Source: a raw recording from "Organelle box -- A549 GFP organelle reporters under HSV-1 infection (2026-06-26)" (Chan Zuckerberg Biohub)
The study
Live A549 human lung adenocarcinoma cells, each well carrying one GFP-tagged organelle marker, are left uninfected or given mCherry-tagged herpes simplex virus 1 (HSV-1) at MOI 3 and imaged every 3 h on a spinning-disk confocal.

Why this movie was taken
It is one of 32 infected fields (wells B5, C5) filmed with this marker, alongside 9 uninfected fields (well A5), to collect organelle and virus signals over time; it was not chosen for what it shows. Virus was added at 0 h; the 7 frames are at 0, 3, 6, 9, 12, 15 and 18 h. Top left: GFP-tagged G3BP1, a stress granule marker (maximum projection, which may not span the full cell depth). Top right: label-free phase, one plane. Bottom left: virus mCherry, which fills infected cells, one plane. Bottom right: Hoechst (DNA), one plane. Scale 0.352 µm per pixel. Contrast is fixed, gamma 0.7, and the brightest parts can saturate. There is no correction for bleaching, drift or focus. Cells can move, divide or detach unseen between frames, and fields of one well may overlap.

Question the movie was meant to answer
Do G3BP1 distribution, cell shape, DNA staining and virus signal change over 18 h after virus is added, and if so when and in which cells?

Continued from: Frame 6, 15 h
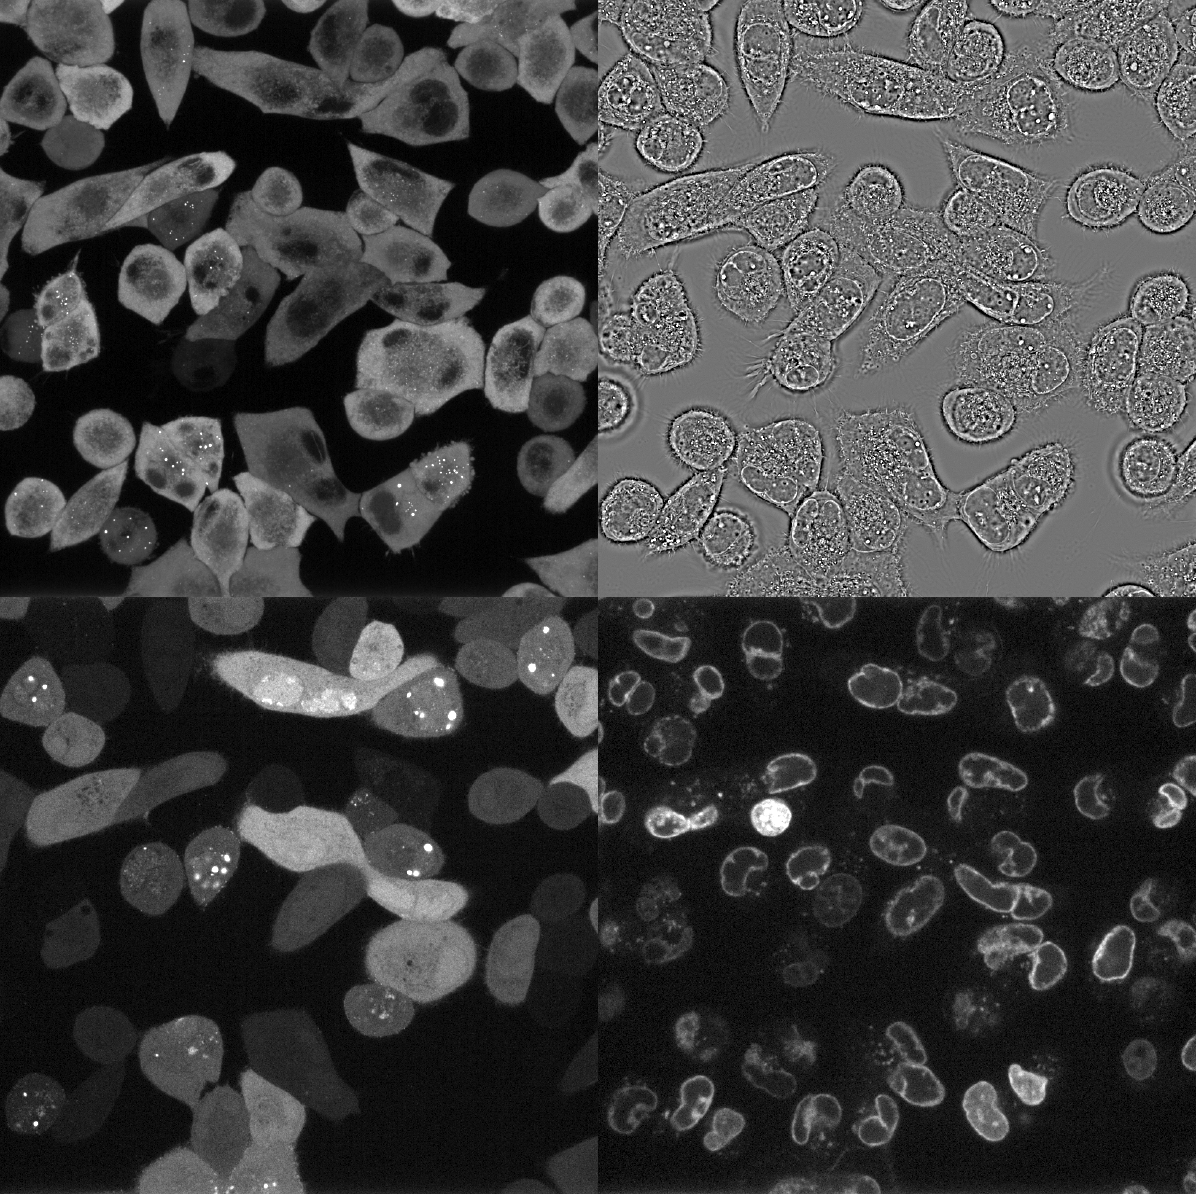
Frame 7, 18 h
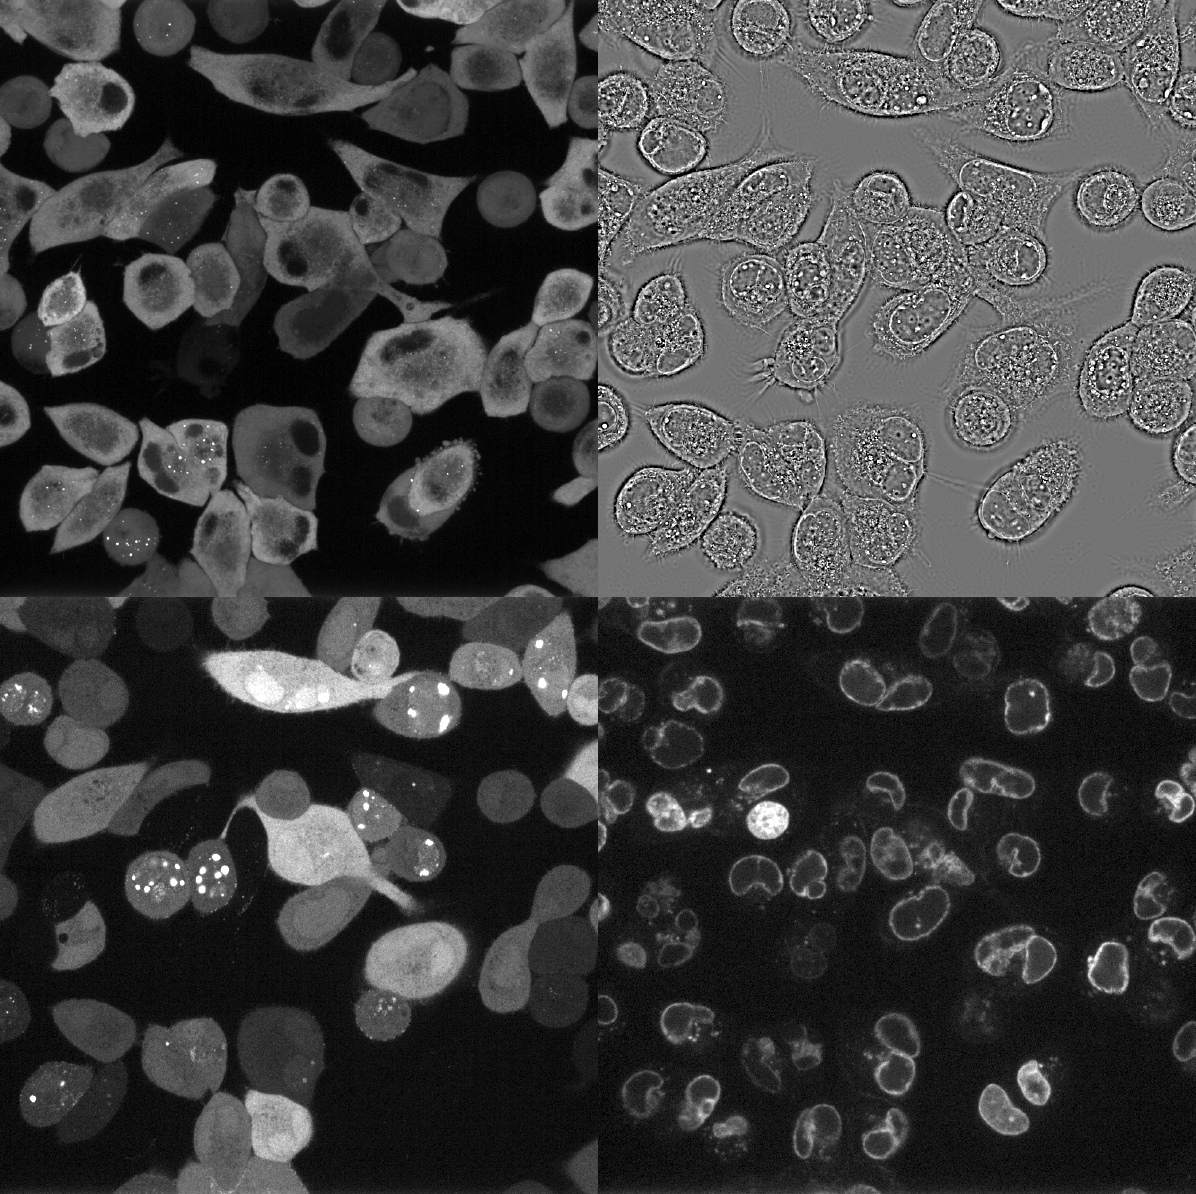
Viral gene expression is still rising, and its intranuclear stage is advancing. The rounded cell that had fine mCherry puncta at 15 h now carries large bodies, and a small cell beside the bright central expresser made the same change. This supports small assemblies growing or merging, though one plane cannot exclude some lying over the nucleus.

Granules keep receding. The body-bearing expresser that gained G3BP1 spots at 15 h is now nearly smooth, fitting late viral suppression. In the granule-bearing pair at the left edge, the lower cell's mCherry has risen steeply and the upper cell has become faintly positive, with granules sparse in both. Yet the original mCherry-positive pair keeps scattered granules, and the blebbing pair loses most of its own, still without detectable mCherry. A rounded, mCherry-negative cell at lower left stays granular, so no single rule covers all cells.

The bright central expresser has gathered its body, leaving thin processes. A spindle cell near the top has apparently rounded, whereas a rounded, weak expresser at lower left has re-spread as its mCherry rose, so rounding is not a one-way effect of infection. DNA rims around dim interiors persist in many expressers.

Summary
HSV-1 expresses its genes in these A549 cells and takes over their nuclei, while some cells condense G3BP1 into stress granules, probably as translation stalls. At 0 h G3BP1 is dispersed and cells are mostly spread and touching. By 3 h some cells round up and one touching pair forms granules. By 6 h granules appear in more cells, while faint mCherry marks a handful of others. By 9 h well over a dozen cells express mCherry; strong expressers keep G3BP1 smooth, but the first granule pair also turns faintly positive. Expression spreads to more than thirty cells by 12 h and more than forty by 15 h, and intensifies through 18 h. DNA rims around dim interiors become common in expressers, consistent with replication compartments. Fine mCherry puncta within nuclear outlines give way to larger bodies, probably viral assemblies. Dense granule clusters peak at 9–12 h and thin out by 15–18 h, consistent with viral suppressors, but some mCherry-negative cells also lose them. No mitosis is seen after 0 h, whereas uninfected fields keep dividing. Cells retract throughout, though one re-spreads by 18 h.

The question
Yes for timing, only partly for cause. All four features change: cell shape and G3BP1 from 3 h, mCherry from 6 h, and DNA pattern in one expresser at 6 h and many from 9 h. Granules are most evident at 6–12 h, mainly in cells without detectable mCherry at that moment, but at least three granule-bearing cells later express virus, in the first pair about 6 h after condensing G3BP1. Retraction occurs with or without mCherry. Three uninfected fields show almost no dense granule clusters, wholesale retraction or DNA rims, and their cells keep spreading and dividing, so these changes go with virus exposure; they are sparser and come from one other well. G3BP1 brightness within cells falls by about a third here but by only about 6% in uninfected fields, so bleaching alone does not explain it; changed cell shape or less protein could. The movie cannot show whether each granule-bearing cell is infected, since weak mCherry may miss infection, and 3 h gaps limit tracking.

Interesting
1. mCherry takes two forms: several of the brightest cells at 15–18 h are largely diffuse, while dimmer ones carry nuclear bodies. These could be different infection stages, viral subpopulations or, if a capsid protein is tagged, tag aggregation (seen with VP26 fusions, PMC3432071). The difference is clear, its meaning uncertain. Test with z-stacks, ICP8 and capsid staining, and clonal virus stocks.

2. A very bright nucleus left of centre persists from 0 to 18 h in a cell that gains granules and never shows detectable mCherry. The lower-right granule pair also keeps bright, filled nuclei and no detectable mCherry. Such cells may be uninfected or abortively infected; in fibroblasts, antiviral signalling starts in rare abortively infected cells (PMC6570482). Moderate confidence; too few cells to generalize. Test with ICP4 staining and viral DNA FISH.

3. The first pair to form granules, at 3 h, turns on mCherry at 9 h, has its densest granules at 12 h and keeps some at 18 h, while most expressers are smooth. Wild-type HSV-1 is not usually seen to accumulate stress granules (PMC4810271), so suppressors may arrive late or incompletely in such cells. High confidence in the order, moderate that these are stress granules. Test with phospho-eIF2α, ICP34.5 and Us11 staining, cycloheximide, PKR knockout and faster imaging.

